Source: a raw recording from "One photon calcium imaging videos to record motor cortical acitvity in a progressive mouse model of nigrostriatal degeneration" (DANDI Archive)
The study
The authors image primary motor cortex (M1) repeatedly in freely moving MitoPark mice, which gradually lose nigrostriatal dopamine neurons, and in controls, during a reach-to-grasp task, to ask how cortical activity and skilled movement relate to declining striatal dopamine.

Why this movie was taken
It is one of many recordings across mice and ages, not chosen for what it shows. This is control mouse ncb1790 at the 20-week age point. Excitatory neurons, listed as layer 5 intratelencephalic (IT) cells, express GCaMP6f (AAV9-CaMKII), which brightens as calcium rises when a neuron fires. M1 is seen from the side through an implanted prism lens with a head-mounted microscope. Left: fluorescence with out-of-focus glow; any blood vessels look dark. Right: same field, local change from baseline (dF/F minus its 25 px blur, so field-wide changes are removed; about -0.2% black to +3.0% white); active neurons would be bright spots, but vessel edges can also show with motion or width changes. The clip is an excerpt of 59.45 s, 171 frames, each averaging 7 raw 20 Hz frames (about 0.35 s). No motion or bleaching correction was applied for this clip. Reach times and scale are not given; orientation may be rotated or mirrored.

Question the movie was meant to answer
Which places in this M1 field change in calcium signal, when and how often, in a control mouse during a reach-to-grasp session?

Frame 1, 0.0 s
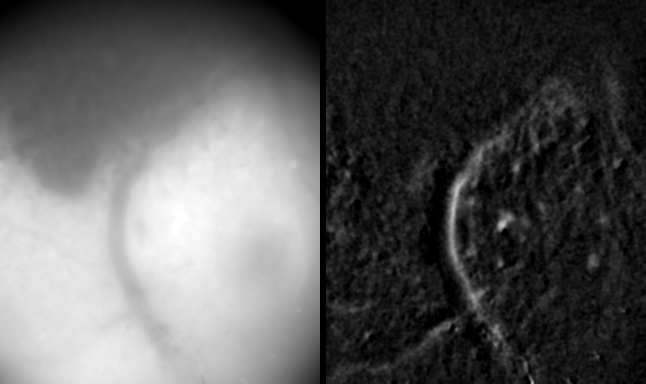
Layer 5 IT neurons in motor cortex send axons to other cortical areas and to the striatum on both sides, so their firing can reach the circuits that select and refine a reach. Each spike opens voltage-gated calcium channels; calcium binds GCaMP6f, which brightens quickly and then fades over some hundreds of milliseconds, longer after a burst. In this control mouse the nigrostriatal dopamine neurons should be intact, so the recording asks how often these cells fire when dopamine supply is normal.

The labelled tissue glows diffusely, probably from many cells and processes above and below focus. A curved vessel crosses it as a dark band because blood absorbs light and carries no GCaMP, and a thinner branch seems to join it; the large dim area may be a bigger surface vessel or poorly labelled tissue.

At this moment a few compact spots in the tissue enclosed by the vessel's curve stand above baseline, plausibly somata with raised calcium. The strongest has a dark flank, so a small shift of the brain may contribute; a rounder, fainter one farther from the vessel lacks an obvious flank. The vessel is the strongest signal, bright along its length with a dark outer side, which fits displacement or narrowing better than firing.

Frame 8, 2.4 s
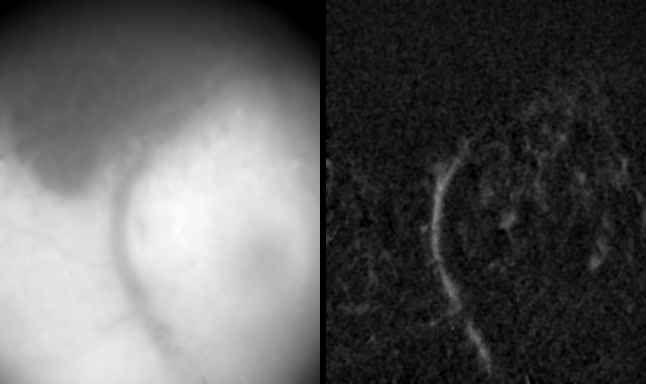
A few neurons probably fired in brief, separate episodes while the brain shifted under the lens. Two compact spots, one beside the vessel's inner wall and one next to the strongest spot, are clear at 0.3 s and largely faded by 1.4 s. Another, across the vessel, appears at 0.7 s and then weakens. Such rapid local decay fits GCaMP6f releasing calcium after short bursts, although movement could still contribute.

The strongest spot persists through 2.4 s but fades, so it more likely reflects sustained or repeated firing in one cell or a small cluster. Its persistence through changes in brain position weakens my earlier suspicion of a motion artefact.

The vessel's inner edge is bright at first, both edges are faintly bright from 1.4 to 2.1 s, and the outer edge alone is bright at 2.4 s. This swap within about 0.3 s favours sideways displacement over narrowing, perhaps from head or body movement. The distant spot's new elongated form at 2.4 s is therefore ambiguous.

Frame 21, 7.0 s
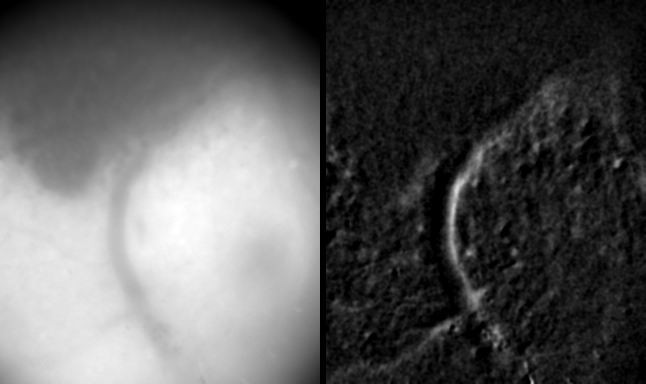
Several neurons inside the vessel's curve fired one after another rather than together. A cell beside the vessel's inner wall is bright by 3.1 s, peaks around 4.9 to 5.6 s and is faint by 7.0 s. One or a few spikes would fade faster with GCaMP6f, so it probably fired repeatedly. The vessel's bright edge switches from inner to outer between 4.9 and 5.6 s, yet this spot stays strong and in place, which favours calcium over motion.

Its neighbours have shorter episodes: one farther along the curve at 3.1 to 3.8 s, another at 4.9 to 5.6 s, and a third at 6.3 s that has weakened by 7.0 s. The third carries a thin extension, possibly a proximal dendrite. Such staggered activity suggests sparse, cell-specific drive, though without reach times it cannot be tied to the movement.

At 7.0 s the brain has shifted: the vessel's inner edge is bright, its outer side dark, and the tissue looks embossed, so weak spots there are unreliable.

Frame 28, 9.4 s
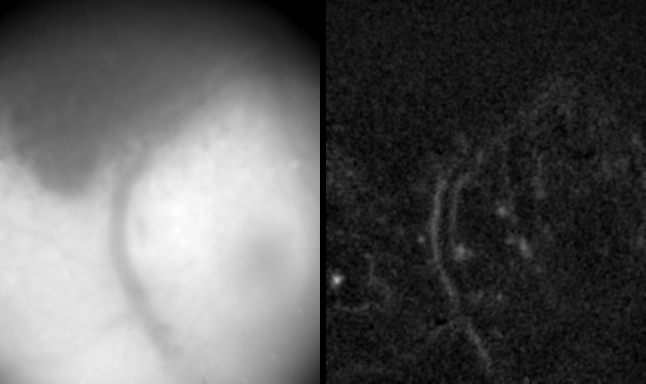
Sparse, staggered firing continues and now clearly involves cells on both sides of the vessel. Inside the curve, a close pair brightens in turn between 7.3 and 8.4 s and then fades. A cell beside it emerges faintly at 7.7 s, stays bright from 8.4 to 9.1 s and is fading at 9.4 s, which suggests a run of spikes. Across the vessel, one compact cell flashes at 7.3 s and a different one, about two cell widths away, flashes at 8.7 s, so two neurons plausibly fired one short burst each. A more distant cell rises from 8.4 s and is strong at 9.1 and 9.4 s, as the cell inside the curve declines. These differing time courses argue against a single shared drive, although the population is too sparsely visible to exclude one.

The embossed texture is largely gone by 8.4 s, so the brain has probably moved back toward its reference position and these spots are more trustworthy. Both vessel edges are faintly bright at 9.4 s; slight narrowing is possible, but jitter or a focus change could explain it. The spot at the inner wall overlaps that edge at 8.7 to 9.1 s, yet it is still there at 9.4 s with the brain back in place, so calcium probably rose in a cell there.

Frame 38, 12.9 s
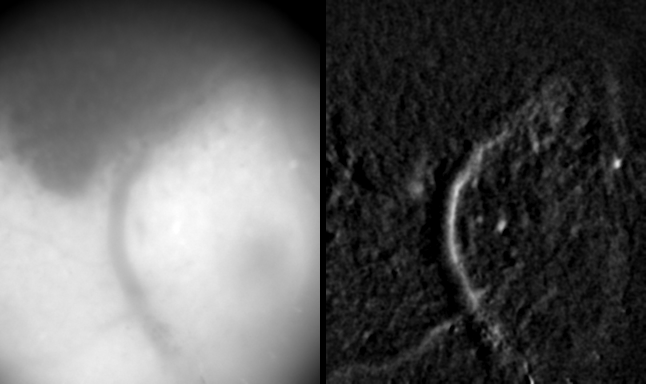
Firing has passed to a different set of neurons. The cells active at 9.4 s, including the distant one across the vessel, have largely faded by 10.1 s, as expected when bursts end and GCaMP6f releases calcium. A patch near the tissue border, beyond the vessel's upper end, rises at 10.1 s, is strong at 10.5 s and still visible at 11.2 s, then declines. Its elongated, clustered form suggests several neurons or a soma with a process.

One cell inside the curve is bright at 11.2 s, weaker at 11.9 s and bright again at 12.2 and 12.9 s, so it probably fired repeatedly. Another, outside the vessel's upper bend, is clear at 10.5 and 12.2 s.

The brain moved one way, most strongly around 11.2 s, then past its reference position the other way by 12.9 s: the vessel's bright edge switched from outer to inner. The inside cell stayed bright through both displacements, favouring calcium. The sharp spot near the field's far margin at 12.9 s is less certain, because it overlies a constantly bright speck.

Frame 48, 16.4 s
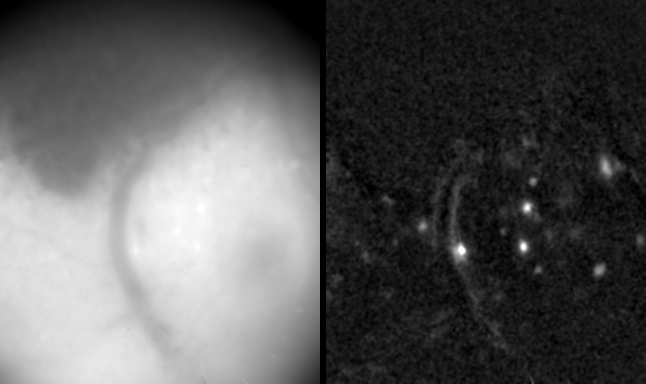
More neurons are now active together than at any earlier point I described, because newly recruited cells join others that are still firing. The cell active at 12.9 s fades, while two neighbours inside the curve and a more distant cell rise from about 13.6 to 14.0 s. One neighbour stays bright from 14.7 to 16.4 s, implying sustained or repeated spiking; the other dims, then brightens strongly at 16.4 s, consistent with a second burst.

A cell at the vessel's inner wall starts to brighten at 15.0 s, and from 15.4 s another across the vessel and an elongated patch near the far margin join it. The inner-wall cell is brightest at 16.4 s, when the vessel edges are weak and the brain is near its reference position, so calcium is the better explanation. Their overlapping activity could reflect shared excitatory input reaching different cells, possibly around a movement, although the staggered onsets leave room for separate drives.

The sharp far-margin spot flagged at 12.9 s fades and returns with brain displacement, so it was probably motion.

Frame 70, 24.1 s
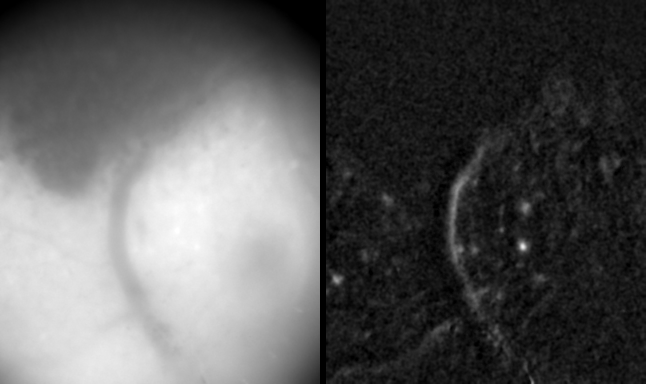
The shared bout of activity spreads to its widest around 18 s, holds for about two more seconds and then subsides. The inner-wall cell and the two neighbours inside the curve are bright at every view from 16.4 to 20.3 s, so they probably fired repeatedly, because GCaMP6f would have faded between isolated spikes. Other cells joined more briefly, including two inside the curve that were up for only about a second from 17.5 s and several across the vessel between 18 and 20 s, while the elongated far patch was strongest from 18.9 to 19.6 s.

The inner-wall cell dimmed from 20.6 s and its two neighbours from about 21.3 s; by 22.8 s each had lost roughly half its signal. The brain sits similarly displaced at 18.9 and 24.1 s, with the vessel's inner edge bright, yet most of these cells are bright only at the earlier time, so falling calcium explains the decline better than motion. Elongated spots at 21.7 s, when the outer edge is bright, are less reliable.

The lower neighbour brightens again from 23.4 s, probably with a new burst, while the upper one keeps fading. The bout lasts several seconds, so it may span more than one movement or a longer behavioural state.

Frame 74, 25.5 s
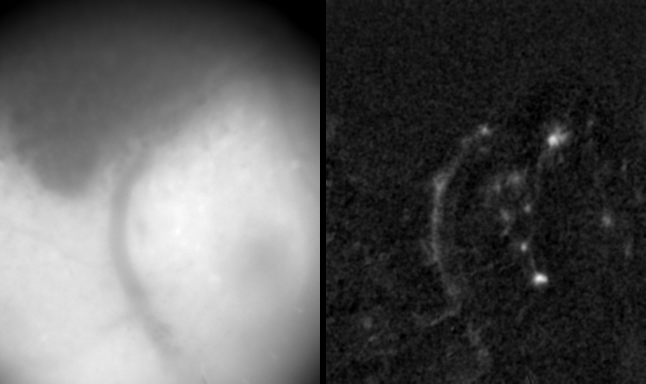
Firing is handed over to two new neurons while the cells left from the earlier bout fall quiet. One, just below the two neighbours inside the curve, is barely visible at 24.1 s, then climbs steadily to its brightest at 25.5 s. A single spike would peak quickly and fade, so this second-long rise implies repeated spiking, with calcium accumulating faster than it is cleared. A thin process from it, visible from 25.2 s, is probably a dendrite.

The second, near the tissue border, starts as a diffuse haze and becomes a bright, soma-like spot by 25.5 s with a trailing process. Meanwhile the lower neighbour's burst decays and the upper one continues to fade. Fuzzy patches nearer the vessel also emerge by 25.5 s, possibly out-of-focus cells or processes.

The brain shifted by 24.5 s, when the vessel's bright edge moved to the outer side, then stayed there while both cells brightened, so motion explains their rise poorly. Their overlapping rises could reflect shared input.

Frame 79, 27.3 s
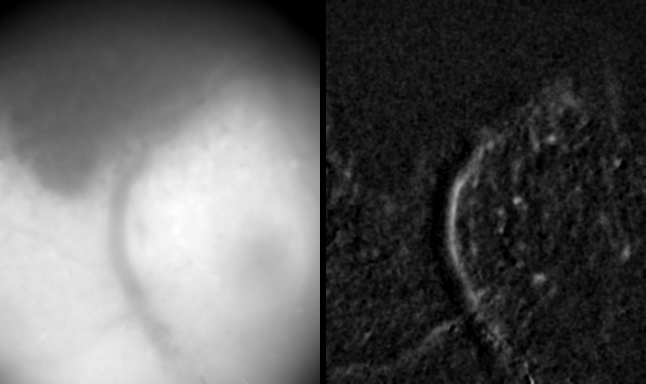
The two neurons that took over the firing are now winding down, and another cell inside the curve has a short burst. The cell below the two neighbours dims most between 25.5 and 26.2 s, then keeps a weaker glow to 27.3 s. That tail is long for GCaMP6f after a few spikes, so either a large calcium load is still being cleared or the cell fires at a lower rate. Its thin process is hard to see by 25.9 s, as expected if calcium leaves a fine dendrite faster than the soma. The border cell stays bright at 25.9 s, then fades steadily.

The new cell, higher inside the curve, appears faintly at 26.2 s, is bright at 26.6 and 26.9 s, and is fading at 27.3 s. The brain swung between those two bright moments, moving the vessel's bright edge from outer to inner, yet this cell stayed bright in place, so calcium explains it best. Displacement is strong again at 27.3 s, making weaker spots uncertain.

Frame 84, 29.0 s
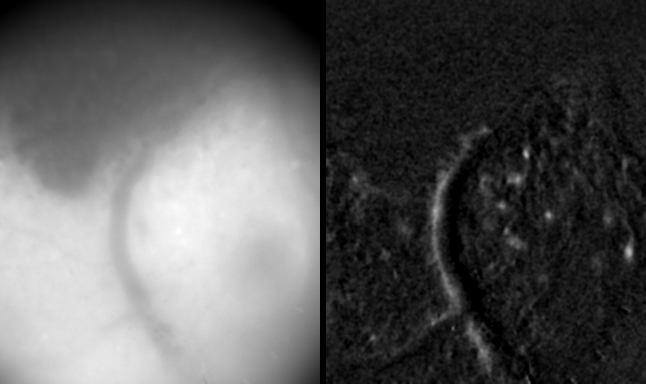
A new group of neurons starts firing at close intervals, with tighter onsets than the bout near 16 s but weaker signals. One cell deep inside the curve and a faint precursor nearer the vessel appear at 27.6 s, when a far-margin cell faintly visible since 27.3 s is still up. By 28.0 s, a close pair higher in the curve, a cell lower down, one across the vessel and a second far-margin cell are also visible. Such wide recruitment within one or two time bins could come from common excitatory input, but this many close onsets among many independently active cells could also coincide by chance, and a link to reaching remains a guess.

Most stay visible through 28.7 s, so they probably fired more than once. The lower cell's signal broadens by then, perhaps as a neighbour joins. Meanwhile, the previous two cells inside the curve finish fading.

The vessel edge was weakening as these cells brightened, which favours calcium over motion. At 29.0 s the brain shifts abruptly and the outer edge lights up, so the pair's dimming and the far-margin spot's brighter, elongated form are uncertain. The deep cell persists in place.

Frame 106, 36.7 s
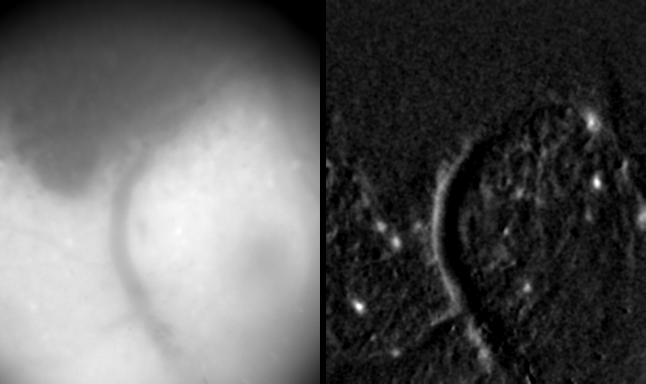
The group active at 28 to 29 s broke up by 30.4 s, and firing then spread to a largely different set of neurons. Only one cell high inside the curve and two near the far margin stayed clear; all three are weaker at 31.5 s. The far-margin signal outlasted the abrupt shift of 29.0 s as displacement eased, so it was probably calcium.

One cell across the vessel is bright at 31.1 to 31.5 s. At 32.2 s the brain jumps to its largest displacement of the recording so far, with the vessel's outer edge bright, and it then eases back unevenly, so weak spots near edges are uncertain. Several cells nonetheless strengthen while the displacement shrinks, which motion explains poorly. A border cell strengthens from 32.9 to 36.7 s, implying repeated spiking. Two cells deep in the curve are bright around 33.9 to 34.3 s, one fading quickly; the lowest peaks near 35.3 s, when another toward the far margin brightens sharply. Across the vessel, one cell strengthens from 33.6 s and a close pair is clear by 36.7 s. Such staggering suggests cell-specific drive. A signal at the extreme margin rises over about a second from 32.2 s and stays strong while displacement varies, so it is probably a cell cut by the edge of the field.

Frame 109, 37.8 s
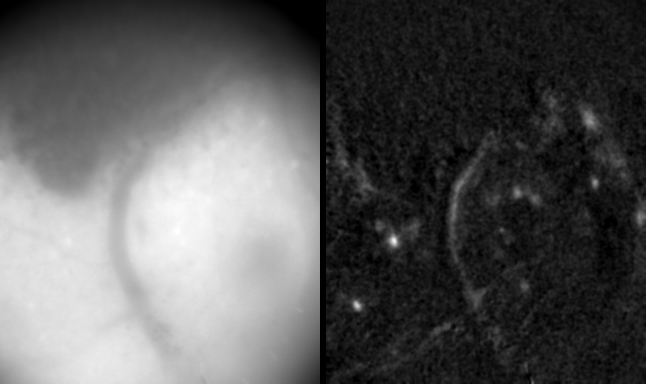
Firing shifts between neighbouring neurons while the brain moves back through its reference position. In the pair across the vessel, the upper cell stays bright at 37.1 s and then fades, whereas the lower one, already bright, strengthens further at 37.4 s and remains strong. A third cell, closer to the vessel, is clearest at 37.1 s and soon becomes diffuse. Common motion would not readily give adjacent cells such opposite time courses, so they probably fired separate bursts.

Inside the curve, one cell becomes clear at 37.1 s and persists, with a weaker neighbour emerging by 37.8 s. The lowest cell there, the border cell and the one toward the far margin decline, consistent with calcium clearing after firing slows. The more distant cell across the vessel stays bright through most of the shift, suggesting sustained firing.

The extreme-margin signal sinks smoothly while the vessel's bright edge switches from outer to inner, as expected for calcium clearing from a cell there.

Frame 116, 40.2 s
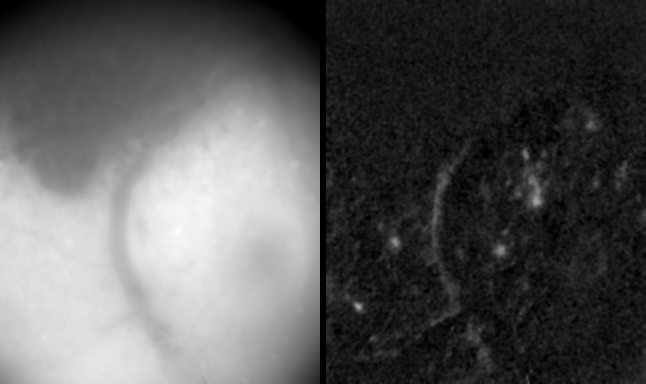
Activity concentrates in one neuron or tight cluster inside the curve while the cells across the vessel wind down. The weak neighbour noted at 37.8 s strengthens until it matches its partner at 38.5 s, then becomes the brighter of the two by 38.8 s as the partner fades. It peaks at 39.5 s and stays strong at 39.9 s, implying repeated spiking, and dims by 40.2 s. A beaded streak leads from it toward the tissue border by 39.5 s. This could be an apical dendrite filling with calcium, although the separate blobs could equally be stacked cells.

Across the vessel, the upper cell of the pair and the third cell brighten again around 38.5 s, then fade. The lower cell and the more distant one decline more slowly, consistent with weakening firing.

A different cell deeper inside the curve appears at 39.9 s, when the vessel edges are faint, and persists at 40.2 s. Because the brain swings back and forth several times, the cells' slower rises and falls fit calcium better than motion.

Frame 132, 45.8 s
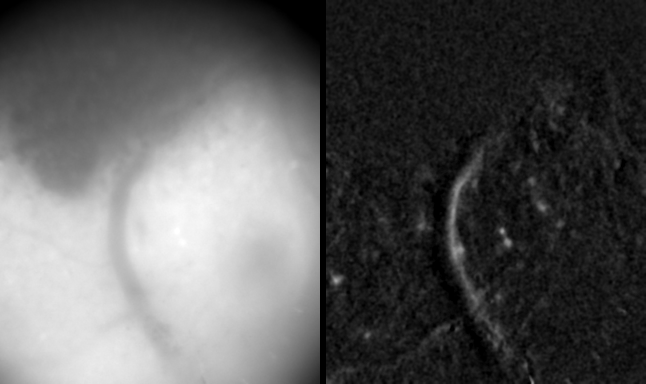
Firing narrows to one long-active cluster inside the curve while most other cells fall quiet, and new cells start up as the cluster fades. The cluster is brightest at 41.3 s, is weaker at 44.1 s and partly recovers at 44.8 s, so it probably fired repeated bursts. Its lower bead dominates at 41.3 s, the upper one rivals it at 43.0 s, and the lower leads again at 44.8 s. These changing proportions weaken my single-dendrite reading and favour stacked cells, although focus shifts could contribute.

At 41.3 s the deeper cell's signal has broken into several fuzzy spots, perhaps neighbours joining it, while a crescent-shaped cell near the vessel's outer wall lights up across from them. All are fading by 43.0 s. The more distant cells across the vessel outlast them but weaken by 44.8 s.

The cluster loses about half of its remaining signal by 45.5 s, before the brain shifts strongly at 45.8 s and the vessel's inner edge brightens, so falling calcium explains the loss. Meanwhile the cell at the vessel's inner wall flares, starting at 45.1 s and brightest at 45.5 s, and the lower member of a sharp inner pair lights up at 45.5 s. Both appear with the brain near its reference position, which points to new firing. The upper member overlies a constantly bright speck and is less certain.

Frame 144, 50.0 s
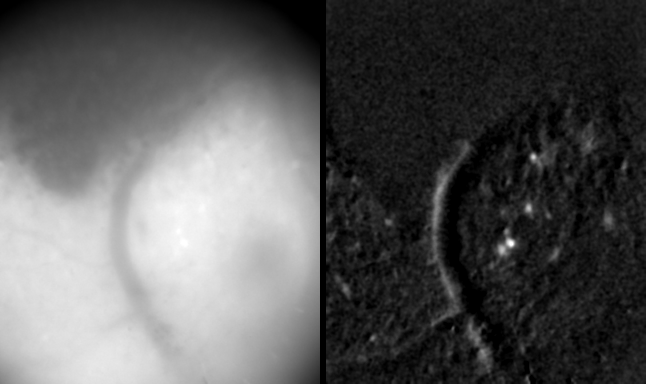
A new bout of firing builds inside the vessel's curve after the lull, passing between neighbouring neurons. One cell above the sharp pair appears by 46.5 s, peaks at 47.9 s and dims by 48.6 s, as expected when a short burst ends and calcium clears. A cell beside the pair is bright at 47.9 s and strongest at 48.3 to 48.6 s, while another toward the far margin reaches a weaker peak at about the same time. Both remain visible at 49.3 s, which suggests repeated spiking. A cell higher in the curve joins at 49.3 s.

The vessel's inner edge stays bright from 45.8 to 49.3 s, so steady displacement cannot easily explain these different time courses. Across the vessel, one cell flashes at 49.3 s and is faint by 50.0 s, consistent with a brief burst. The streak leading to it follows the dim region's border, so it may be a shifted edge rather than a dendrite.

The sharp spot that dominates at 50.0 s flares at 48.6 s and again at 49.7 s, the second time with the brain near its reference position, so it is probably a neuron firing two bursts even though it overlies a constant speck. At 50.0 s the brain jumps the other way; the higher cell persists through the jump, favouring calcium.

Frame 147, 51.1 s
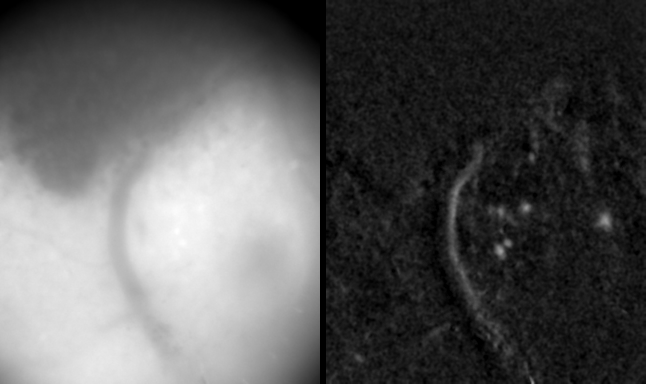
A neuron toward the far margin fires again while the cells inside the curve keep firing more weakly. The cell, active a second or two earlier, has sunk to a faint haze at 50.0 s, becomes compact by 50.7 s and stays strong at 51.1 s, although the vessel's bright edge switches from outer to inner between those last two moments. A renewed run of spikes fits this better than motion.

Inside the curve, the sharp spot dims by 50.4 s while the brain is still displaced, as expected when its burst ends and calcium clears. Its neighbour becomes the brighter of the two by 50.7 s, then weakens. The cell above them persists through the displacement change, suggesting continued firing. Between it and the vessel, a diffuse patch emerges at 50.4 to 50.7 s and resolves into small spots at 51.1 s, perhaps newly active cells or processes coming into focus. The uppermost compact spot fades quickly after 50.0 s, consistent with a brief burst ending; its decline began before the brain jumped.

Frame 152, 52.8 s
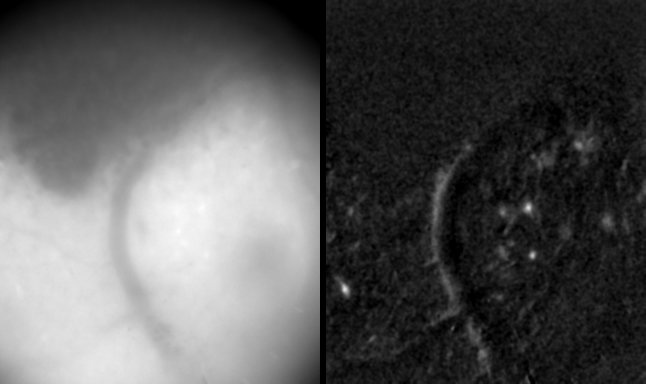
A new group of neurons on both sides of the vessel starts firing within about a second, while the cells active at 51.1 s wind down. A border cell and an elongated cell well across the vessel appear by 51.8 s; a compact cell inside the curve and a fainter one across the vessel follow at 52.1 s. All four stand out at 52.5 s, when the vessel edges are weak and the brain is near its reference position, so calcium explains them better than motion. Such close onsets could reflect shared excitatory input, but a few coincident starts may also be chance, and any link to a reach is unknown.

The patch that broke into spots at 51.1 s becomes one compact cell by 51.4 s, then fades, supporting a newly active neuron. Its neighbour is strongest at 52.5 s, probably from renewed spiking, whereas the sharp pair and far-margin cell decline.

At 52.8 s the outer edge is bright, making the border cell's blurring ambiguous. The elongated cell persists through the shift.

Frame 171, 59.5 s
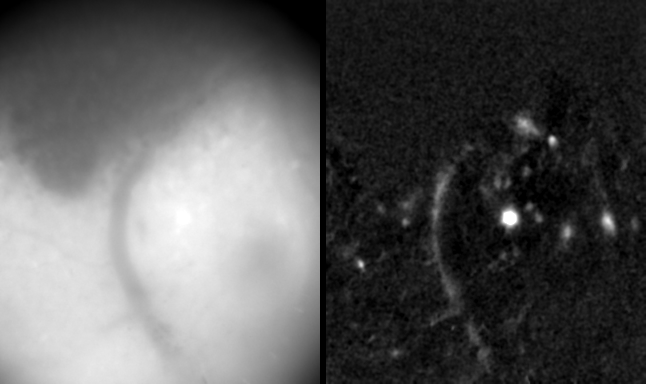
One neuron inside the curve enters the strongest sustained burst I have described, while its neighbours fire shorter, separate bursts. It rises sharply between 52.8 and 53.9 s and then stays at the display's upper limit to 59.5 s, standing out even in raw fluorescence. The area at that limit keeps growing, apart from a dip around 57.4 s, so the signal is probably still climbing at the end and its true peak is hidden. Over five seconds without lasting decay implies repeated spiking that keeps reloading calcium, although a tight cluster remains possible. A weaker signal at the same place, from 0.0 s, faded within a few seconds, so this cell probably can return to rest.

The cell below it is bright at 53.9 s, dim at 54.9 s and bright again at 56.0 s before fading, consistent with two bursts. Near the tissue border, a close pair brightens until 56.0 s; one then fades first, and the other weakens by 59.5 s as the adjacent diffuse patch strengthens. Toward the far margin, one cell declines after 57.4 s while another rebounds at 59.5 s with a thin extension, perhaps a dendrite.

Both vessel edges are faint at 57.7 s and the outer edge is bright from 58.1 s, yet these cells change in opposite directions, which shared motion explains poorly. The clip ends with activity still passing between cells, its relation to reaching unknown.

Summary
Layer 5 IT neurons carry motor cortex output to other cortical areas and to the striatum on both sides (PMC10601372), and GCaMP6f brightens as spikes admit calcium. Over 59 s, firing was sparse and kept passing between cells on both sides of the vessel, mostly inside its curve. Early bursts were brief and staggered (0 to 13 s). A shared bout built from 13.6 s, was widest around 18 s, when about 13 sites were up together, and had largely subsided by about 23 s. Smaller groups started within about a second of each other at 27.6 to 28.0 s and 51.8 to 52.5 s. Between them, firing moved among neighbours, narrowed to one cluster near 41 to 45 s, then spread again. From 53.9 s one cell, or a tight cluster, stayed bright until the end, visible even in raw fluorescence, so it probably spiked repeatedly. The brain moved throughout, switching the vessel's bright edge, but never by more than about a sixth of a bright cell's width, and most calcium changes did not follow those shifts.

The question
The movie answers this partly. It shows local calcium rises at about 70 sites inside the curve, across the vessel, at the tissue border and toward the far margin. Counting rises above 0.8%, an active site had about two per minute, typically lasting about 1 s and at most about 13 s; these numbers depend on that threshold and leave out silent cells. The 29.0 and 59.5 s frames are good evidence: the brain is displaced in the same direction in both, yet largely different cells are bright. The 12.9 s frame urges caution, because a far-margin spot over a constantly bright speck came and went with displacement. Single clips of this mouse at 18 weeks and of another control at 20 weeks show similarly brief, scattered events. Reliable rates need full motion correction and cell extraction. Field-wide signals were removed, and without reach times or matched groups of mice, neither movement nor dopamine effects can be judged.

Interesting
1. One cell stays bright from 53.9 to 59.5 s, longer than most, although one cell inside the curve stayed raised for about 13 s (14 to 27 s). It may encode posture or a behavioural state, or be a tight cluster or an unhealthy, calcium-overloaded cell. A weaker signal at the same place faded after 0 s, and at 18 weeks a cell at the matching place flared for about 3 s and recovered, which argues against chronic overload if it is the same cell. I am confident of the signal and unsure of the cause. Test: follow it for the whole session and across ages, align it to behaviour, and resolve it with two-photon imaging.

2. Cells share slow bouts but also hand over firing one by one. The number of cells up together varies more than expected from independently timed cells, as in the bout of 14 to 23 s, whereas the close onsets at 27.6 to 28.0 s and 51.8 to 52.5 s are no tighter than chance. This could mean a slow shared drive, such as a behavioural state, on top of cell-specific drive. Confidence is moderate, because 0.35 s averaging hides order. Test: compare full-rate, motion-corrected traces with aligned reaches.

3. Thin extensions accompany some bright cells, as at the far margin at 59.5 s. They may be dendrites sharing somatic calcium, or shifted edges. A clearer straight process on a bright cell in this mouse's 18-week clip makes dendrites plausible. Confidence is low to moderate. Test: sparse labelling with two-photon imaging, checking whether soma and process signals covary after motion correction.

